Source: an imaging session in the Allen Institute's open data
# A motor cortex cell that followed the reward port, and one that only seemed to drive it

In this session a mouse was meant to pull a water port toward her mouth with the activity of one neuron in motor cortex. The port arrived on 46 of 59 trials. It came quickly after the first few attempts, and near the end it stopped coming. That looks like an animal who learned the task and then gave up.

The cells tell a different story. The one connected to the port showed no detectable bursts and no response to the start of a trial. The port ran mostly on random flicker in that cell's light, and performance followed a slow drift in its brightness and one adjustment by the experimenter. Meanwhile another cell, with no influence on the port, brightened as the port drew near and subsided once the mouse had drunk. The session is in effect an accidental control experiment. It gives a narrow view of motor cortex while reward approaches on a schedule that the animal does not appear to control.

## The circuit and the experiment

The upper layers of motor cortex combine sensory input with signals about intended movement and pass the result to deeper output neurons. A brain-computer interface tests how flexible this circuit is by making reward depend on one chosen cell, the conditioned cell. In a published version of the task, mice raised that cell's activity within tens of trials while most of its neighbours changed little. Brief bursts drove the port, and most of its travel came in the last second before reward (Daie and colleagues, bioRxiv, 2026).

Here a two-photon microscope followed 29 hand-picked sites, presumed to be cell bodies, in the primary motor cortex of a female mouse nearly five months old. They lay 120 µm deep, around the top of layer 2/3, and were sampled 58 times a second through small measuring windows, repositioned twice a second to follow the tissue. About three minutes of rest came first, and later eleven minutes of task.

Each trial waited for the conditioned cell to be briefly dim, then began with the port drawn back 7 mm and a tone. Whenever the cell was brighter than a threshold, set close to its median at rest, the port advanced at a speed proportional to the excess. If it arrived within 10 seconds, a lick released water. The mouse collected 45 of the 46 rewards on offer. From the nineteenth trial the gain was lowered 2.6-fold, so the same brightness bought less movement. Two of the 13 failures came during a stall in the recording. The command to the port followed the cell's light by about 40 ms.

The source of the fluorescence is uncertain. The mouse carried the gene-editing enzyme Cas9, but her records name no calcium indicator, injection or edited gene, and they list the red detector for these recordings. Cell types, previous training and her degree of thirst are also unknown. All percentages of brightness below refer to raw light, which cannot be converted to firing rates.

## 1. Only two of 29 cells carried a clear signal

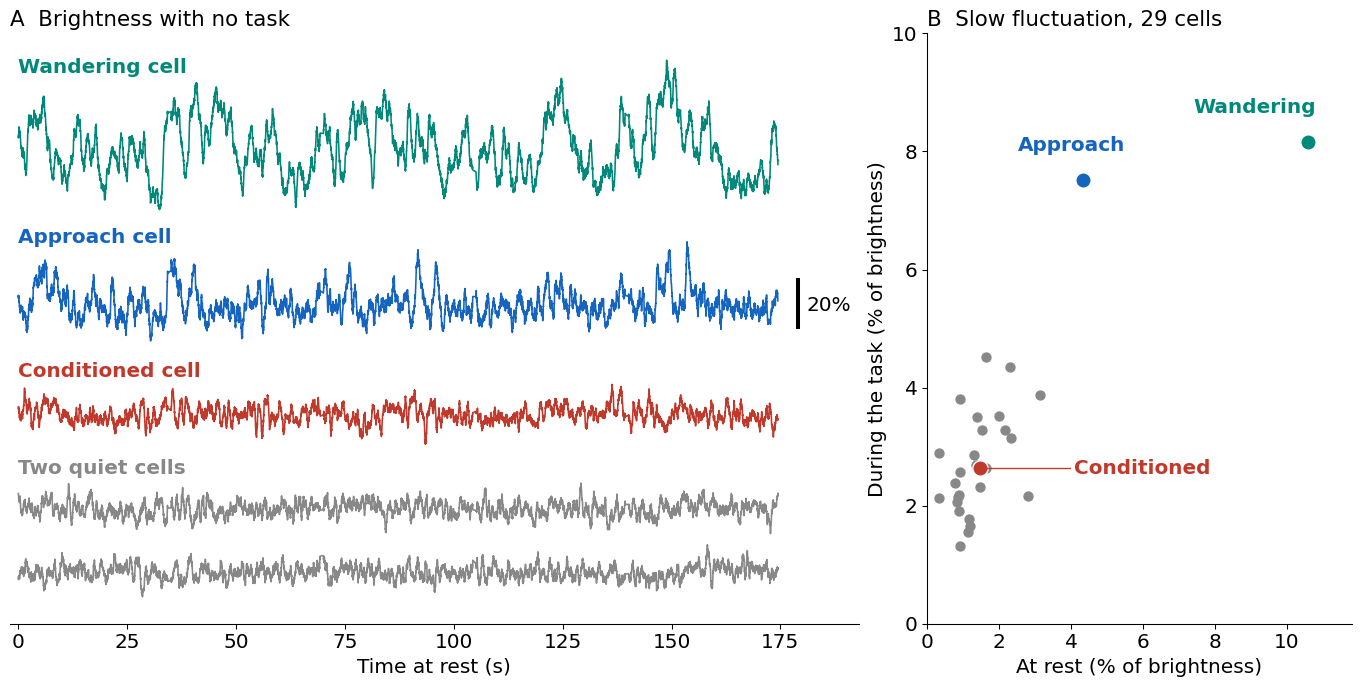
Most cells shone with an almost constant light, overlaid by flicker of about 15% from one frame to the next. In the median cell this flicker made up 97% of the variance at rest. Its variance grew in proportion to each cell's brightness (r = 0.96 across cells), which is the signature of photons arriving at random.

Two cells stood out once gradual drift was set aside. Their slow fluctuations, meaning the standard deviation of changes that persist for about half a second, were 10.6% and 4.3% at rest. The other 27, called the quiet cells here, had a median of 1.3% and a maximum of 3.1%. The conditioned cell was the brightest in the sample, but at 1.5% it was an ordinary quiet cell.

The two lively cells differed in character. The "wandering cell" had no obvious floor. It swung between 26% below and 37% above its mean, and at rest each level persisted for a second or two. The "approach cell", named for its behaviour in the task, tended to sit low and make upward excursions of up to 26% that lasted a second or so. During the task its slow fluctuation grew to 7.5%, while that of the wandering cell fell to 8.2%.

If the light reports calcium, these are the shapes expected of a neuron that fires continuously at a changing rate and of one that fires in episodes. The flatness of the rest need not mean that the cortex was silent. One guess is that a steady background swamped a weak activity signal, as could happen if a green indicator were viewed through the red detector.

## 2. The two lively cells rose and fell together, with or without a task

At rest, with drift removed, the wandering and approach cells were correlated at r = 0.42 on a half-second scale, against 0.05 for the median pair. In the task the figure was 0.30 (median pair 0.13), or 0.27 once brain motion and fluctuations shared with the quiet cells were discounted. The pair's three values exceeded every control in which one trace was slid in time against the other. The match was best at zero delay, so neither cell clearly led.

They were not one cell counted twice, because their frame-to-frame flicker was essentially independent. Nor were they simply the cells most shaken by movement. The quiet cells, many of which are good motion detectors, predicted almost none of their variance at rest. The wandering cell kept almost its full amplitude during the stillest half of the rest period. The pair's correlation did fall to 0.25 in those still stretches, so some of their coupling belongs to moments when the animal stirred.

The coupling therefore existed before the day's first trial. A common input related to arousal or small movements is a plausible cause, as is shared blood flow. No pupil or body measurements were available to test this.

## 3. The conditioned cell moved the port without bursting

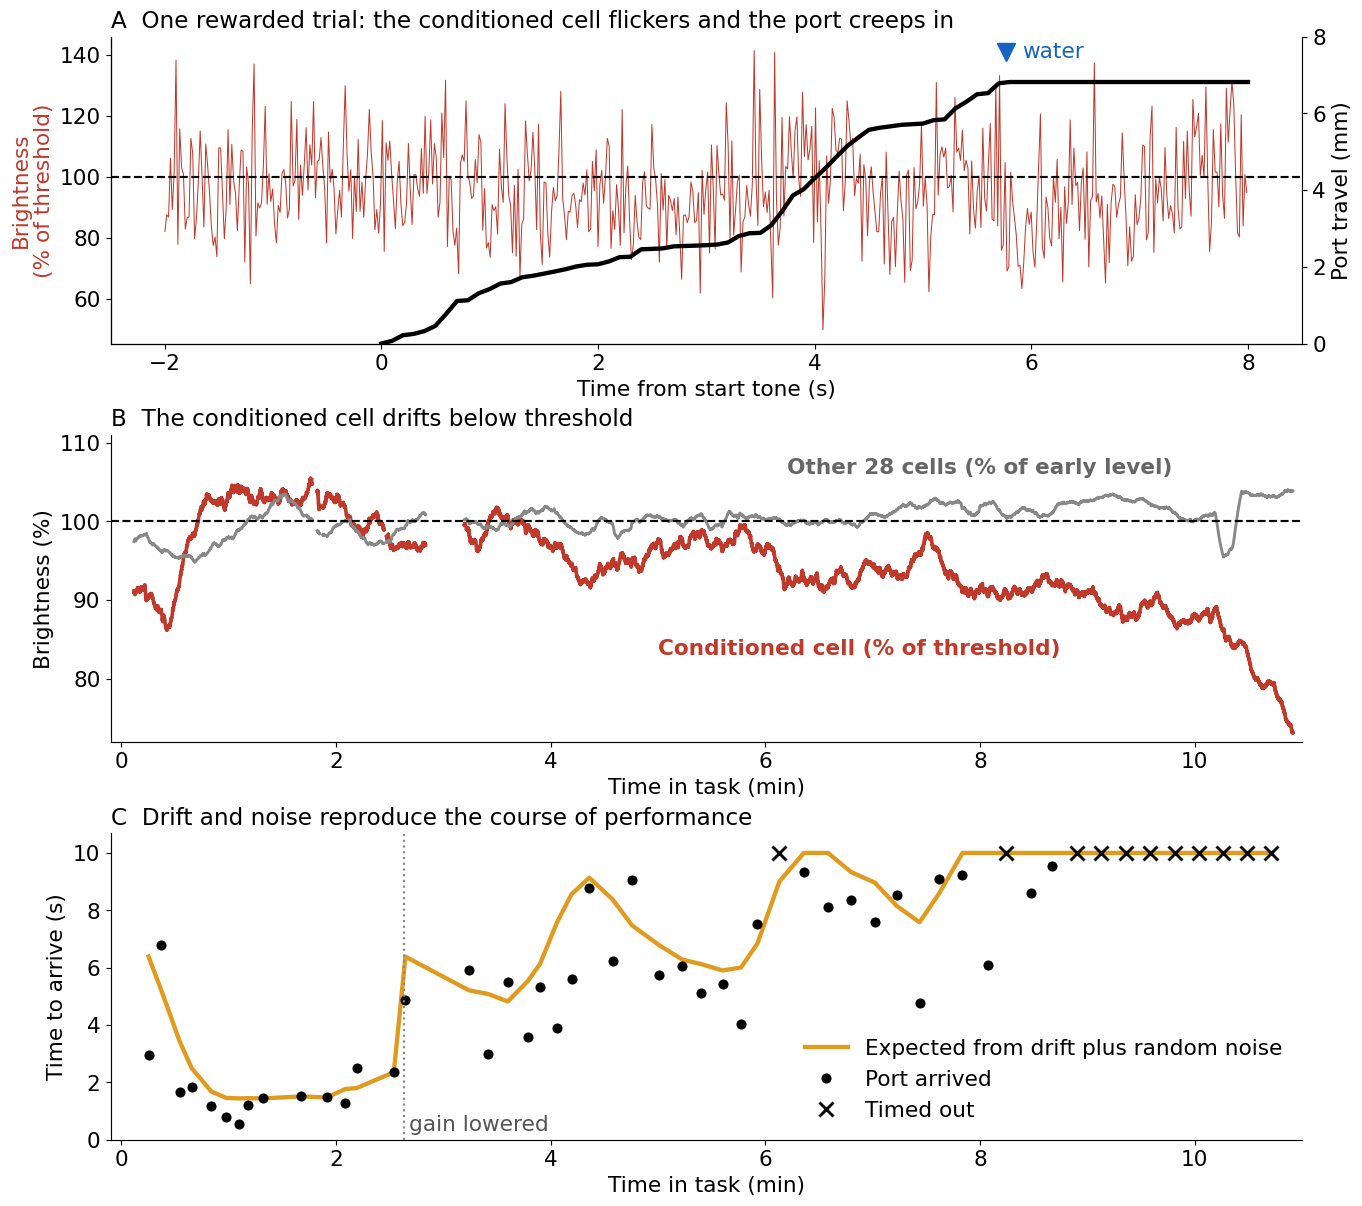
The conditioned cell ignored the tone. Its brightness changed by 0.1 ± 0.6% (mean ± standard error) in the following two seconds, and this response did not grow across trials. In the last second before the port arrived it rose by only 0.9 ± 0.8%. It was no brighter during trials than between them. After the gain was lowered, the final second contributed a median 16% of the port's travel, just what constant speed would give. The late surge described in mice that learn this task was absent.

The port moved because the threshold sat in the middle of the flicker. At rest, 48% of frames already exceeded it. Every upward flicker pushed the port forward and no downward flicker pulled it back, so noise worked like a ratchet. A small electrical offset added about 1 mm per 10 seconds even with no signal at all.

Of the 53 trials with complete imaging, 42 ended with the port arriving. A simulated cell with the same slow baseline and nothing but random flicker achieved 37 (95% range 35 to 40). It also reproduced the sequence of trial durations (orange line; r = 0.93, or 0.84 among trials at the lower gain). Averaging the real cell's light over a quarter of a second, which would preserve a typical calcium burst but suppress flicker, left only 12 successes.

Pure flicker fell a little short of the real performance, so slower fluctuations, including brain motion, did help. They did not need to be timed to the task. When the real fluctuations were displaced to random moments, they still gave 42 successes (39 to 45). Trials then averaged 6.3 seconds, against 6.2 with the true timing (p = 0.23). The neuron may well have fired, but nothing in its light shows that firing was deployed to earn water.

## 4. A drifting baseline imitated first learning and then giving up

The port took 2.9 and 6.8 seconds to arrive on the second and third trials, and a median of 1.5 seconds on the next fifteen. This improvement coincided with a 14% rise in the conditioned cell's baseline, about half a minute into the task. A sustained rise in firing cannot be excluded. But the cell was equally bright during and between trials, the rise only restored it to roughly its resting level, and several other cells rose by 10 to 14% over the same interval.

Then the cell faded. Compared with its early plateau it was 14% dimmer by the tenth minute and 23% dimmer in the last half-minute. The median neighbour ended 4% brighter. The share of frames above threshold fell from 57% to 6%. Median trial duration lengthened from 5.5 seconds soon after the gain change to 8.6 seconds, and the last nine trials all failed. With the baseline held at its fourth-minute level, the same fluctuations would have brought the port in on all nine.

The cause of the fading is unknown. General bleaching does not fit, because the field as a whole kept its brightness. A small slip of the tissue could suffice, since moving this cell's window 2 µm sideways changed its light by 9%. Just after ten minutes the whole field dimmed by 12% for five seconds and its estimated depth shifted, as if refocused, but the cell went on fading. Other cells drifted too, ending between 13% dimmer and 18% brighter. The conditioned cell had the largest fall, and it was the only one whose drift mattered for reward.

## 5. The approach cell tracked the port's nearness more than the passage of time

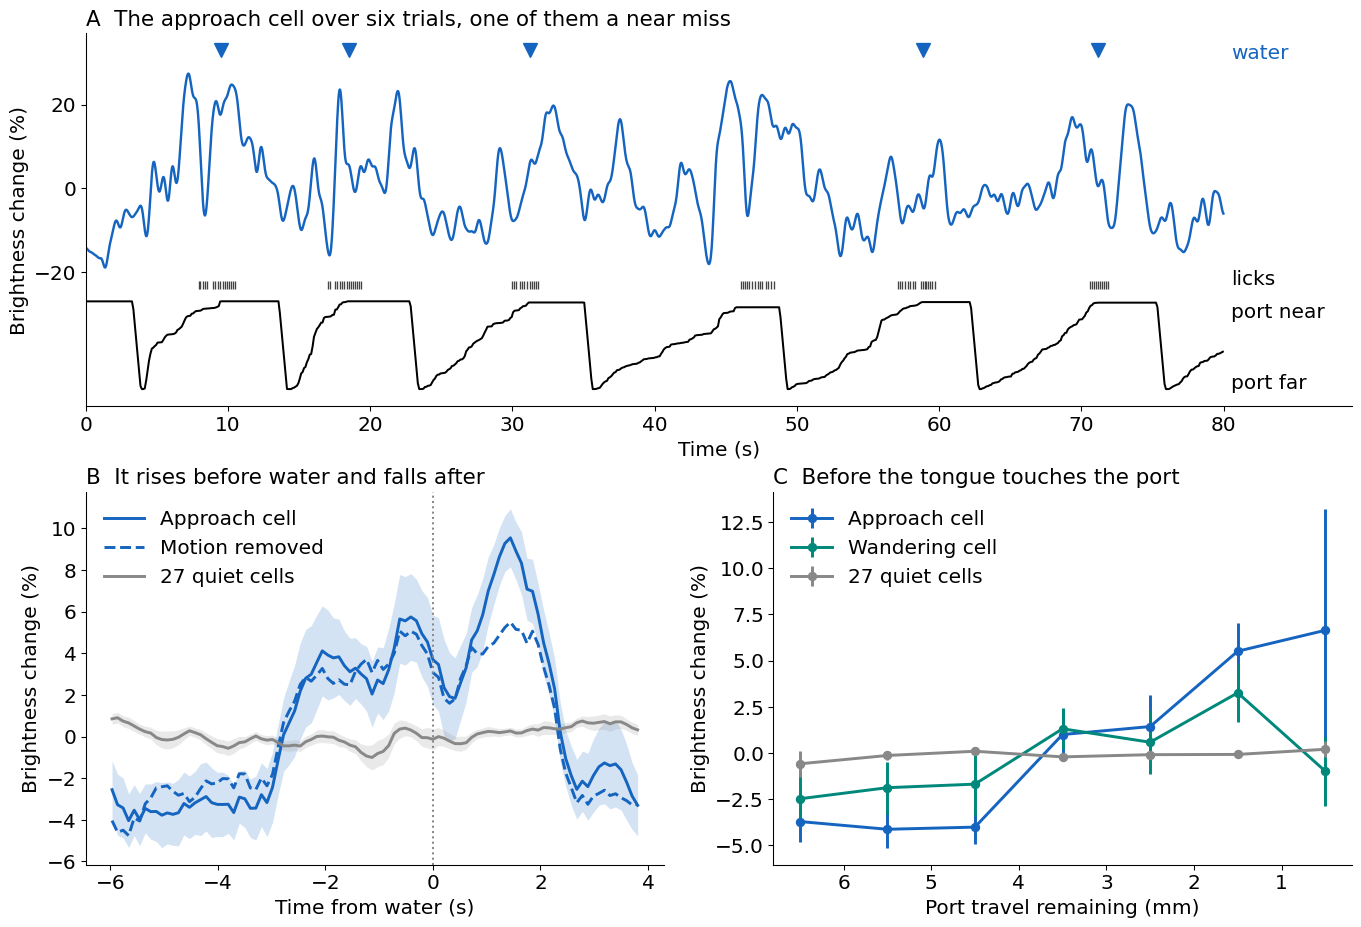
The long, irregular trials that followed the gain change showed what the approach cell follows. It did not brighten at the tone. On average it began to rise about three seconds before water. In the final second it was 7.8 ± 1.9% brighter than it had been three to five seconds before water, and it rose on 20 of these 26 rewarded trials. Single trials showed irregular peaks, and the sustained rise in the figure is an average.

The rise began before the tongue touched the port. Counting only moments before first contact, across 38 trials, the cell was 8.7% brighter with the port within 2.5 mm of its goal than with more than 4.5 mm to go (p < 0.001 against time-shifted controls). The difference held in odd and even trials (9.8% and 7.4%), and 6.5% remained after discounting motion and shared fluctuations. The median quiet cell changed by 0.2%. The conditioned cell changed by 2.1%, but that is expected, since its brightness is what brought the port near.

Because the port's speed varied, distance and elapsed time could be partly separated. At a given time after the tone, the approach cell gained 1.7% for each millimetre of approach (p = 0.005). At a given distance it gained only 0.1% per second (p = 0.8). It did not behave like a clock started by the tone.

It was not a simple distance gauge either. It peaked about a second and a half after water, partly because of motion. It then dropped by 10% (about 8% with motion discounted) within roughly another second and a half, falling on 39 of 44 trials, while the port stayed at the mouth. That also argues against stray light from the port as the cause. Water was not required. The cell rose by 11% one to two seconds after unrewarded licking began, with increases in 8 of 11 bouts.

The wandering cell showed a weaker, less consistent preference for a near port, 4.8%. Its clearest signal came as licking began. It dimmed by 10% about half a second after first contact, falling in 49 of 59 bouts, and 8% remained with motion discounted, so it may be briefly inhibited as the tongue starts work. It then brightened by 6% one to two seconds after water and subsided with the approach cell. That cell also dipped at first contact, by 5%, but no more than the most motion-sensitive quiet cells.

Activity that builds before a movement is well known in frontal cortex. The best guess here is that the approach cell reflects preparing and sustaining movements toward a port that is worth licking. Touch from the advancing port could trigger it, and so could licks that fell short and went undetected. Blood flow is a further rival. Even an activity-independent fluorescent protein can show behaviour-linked signals in individual cortical neurons as vessels change diameter (Yogesh and colleagues, eLife, 2025). A nearby vessel could affect just two sites, so a neural origin is unproven.

## 6. Water gave licking a stereotyped end

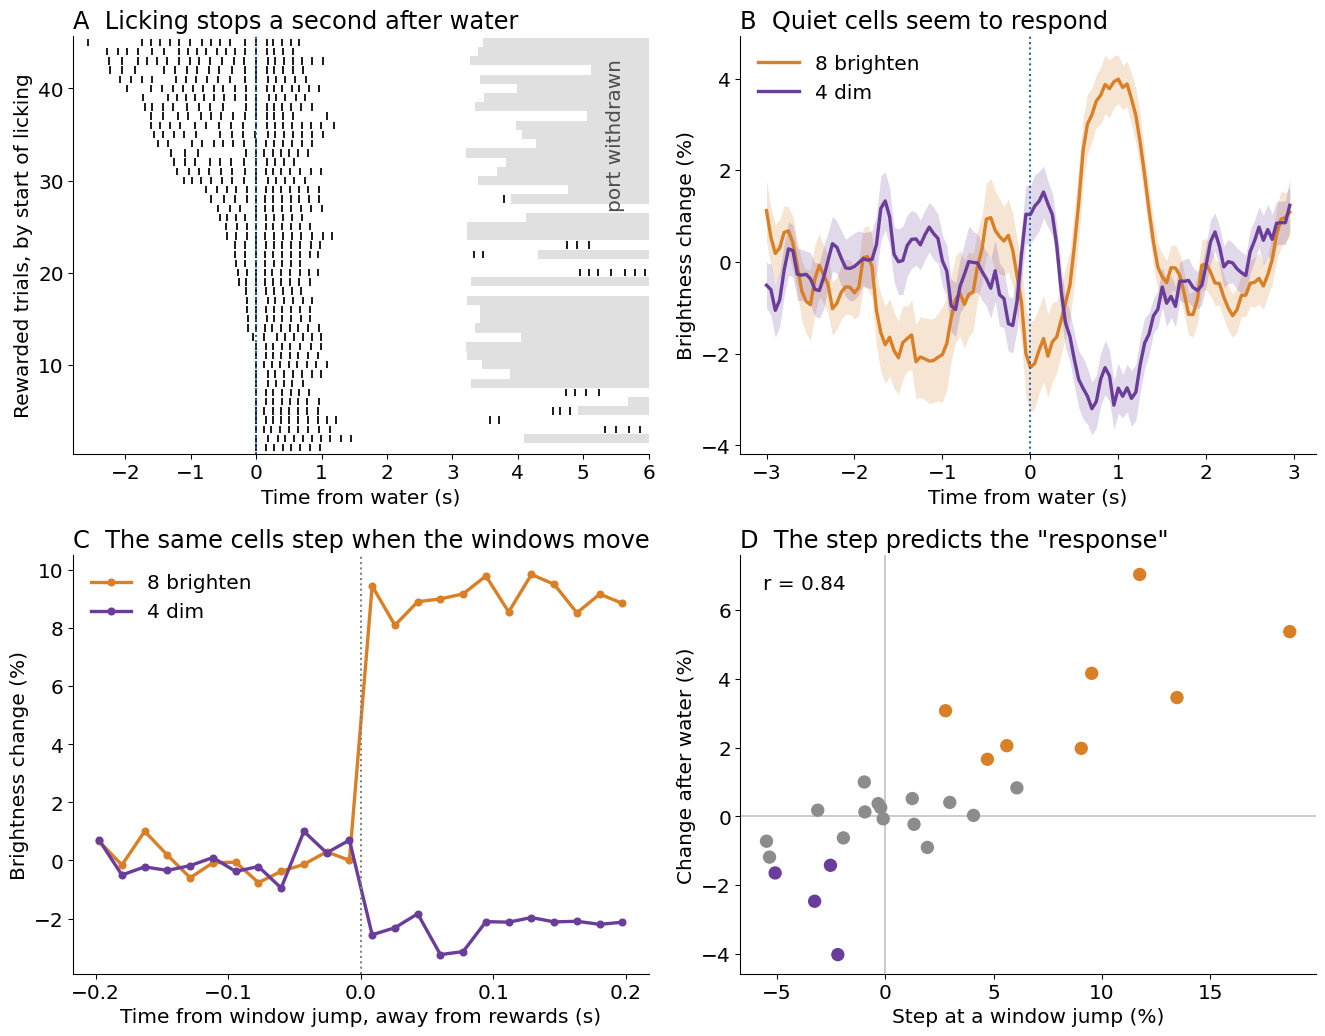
The mouse's licking was closely tied to the port. On 32 of 45 rewarded trials her tongue touched it before it had finished travelling. First contact typically came with about 1 mm to go, although the limit of her reach must partly set that distance.

Water sped the rhythm from 6.1 to 7.0 licks per second, with an increase on 16 of the 18 trials that had enough early licks to compare. The bout then ended a median of 0.94 seconds after water and never later than 1.5 seconds, however long she had already been licking. The port remained for at least three seconds. After nine rewards she went back to it, but only following a pause.

Bouts without water had no such set length. The 11 with at least three licks lasted from 0.3 to 5.3 seconds, some stopping unprompted and some as the port withdrew. A reasonable guess is that feedback from the mouth halts the circuits for licking once the drop has been taken. The approach cell's fall followed that stopping point by about a second.

Three of those dry bouts came on trials that timed out with the port only about half a millimetre short. She licked 14 to 19 times over 2.3 to 3.2 seconds, no longer than in her longest rewarded bouts. One was the fourth trial from the end, more than 80 seconds after her last drink. She was still trying, so the closing run of failures is poorly explained by lost interest.

## 7. Most apparent reward responses came from brain motion and the microscope's pursuit of it

Twelve of the 27 quiet cells changed reliably between 0.5 and 1.3 seconds after water. Eight brightened by 2 to 7% and four dimmed by 1.5 to 4%. This resembles a circuit split into reward-excited and reward-inhibited neurons, but the two groups traced near mirror images of each other even before the water came.

The tissue was moving. Licking is known to move the brain under the microscope (Ryan and colleagues, Journal of Physiology, 2020), and here the image was displaced sideways by a few micrometres in 58% of measurements taken during licking and in 15% of the others. The measuring windows followed late, in jumps of about 3.5 µm.

Those jumps changed the light by themselves. Far from any reward, the eight "excited" cells brightened by 9% in the very frame in which the windows moved, and the four "inhibited" cells dimmed by 3%. Each cell's step predicted the sign and size of its apparent reward response (r = 0.84 across the 27 cells). After water, the eight were 5% above their usual level while the windows were displaced, and 2% below it when they were not. Discounting sideways shifts left only one of the twelve still responding, by 4%, whereas discounting the estimated shifts in depth left ten.

Probably the brain settled back as drinking ended while the windows lagged behind, taking in more of some cells and less of others. The tone, for its part, brightened no cell significantly. It was followed by a field-wide dimming of 0.8%, which movement or blood flow could equally explain.

## What this session shows

In this one mouse, a 78% success rate and an apparent early improvement arose without any detectable trial-timed activity in the conditioned cell. That says little about whether her motor cortex could learn, because the port probably gave it almost no usable feedback. It also says nothing about gene editing.

The best evidence of circuit activity comes from two cells that fluctuated together at rest and in the task. One dimmed as licking began. The other rose as reward came within reach and fell when drinking was over. Two hand-picked cells cannot show how common this is. They do suggest that activity leading up to reward in motor cortex can follow the port without driving it, a distinction that is hard to see when the interface works.

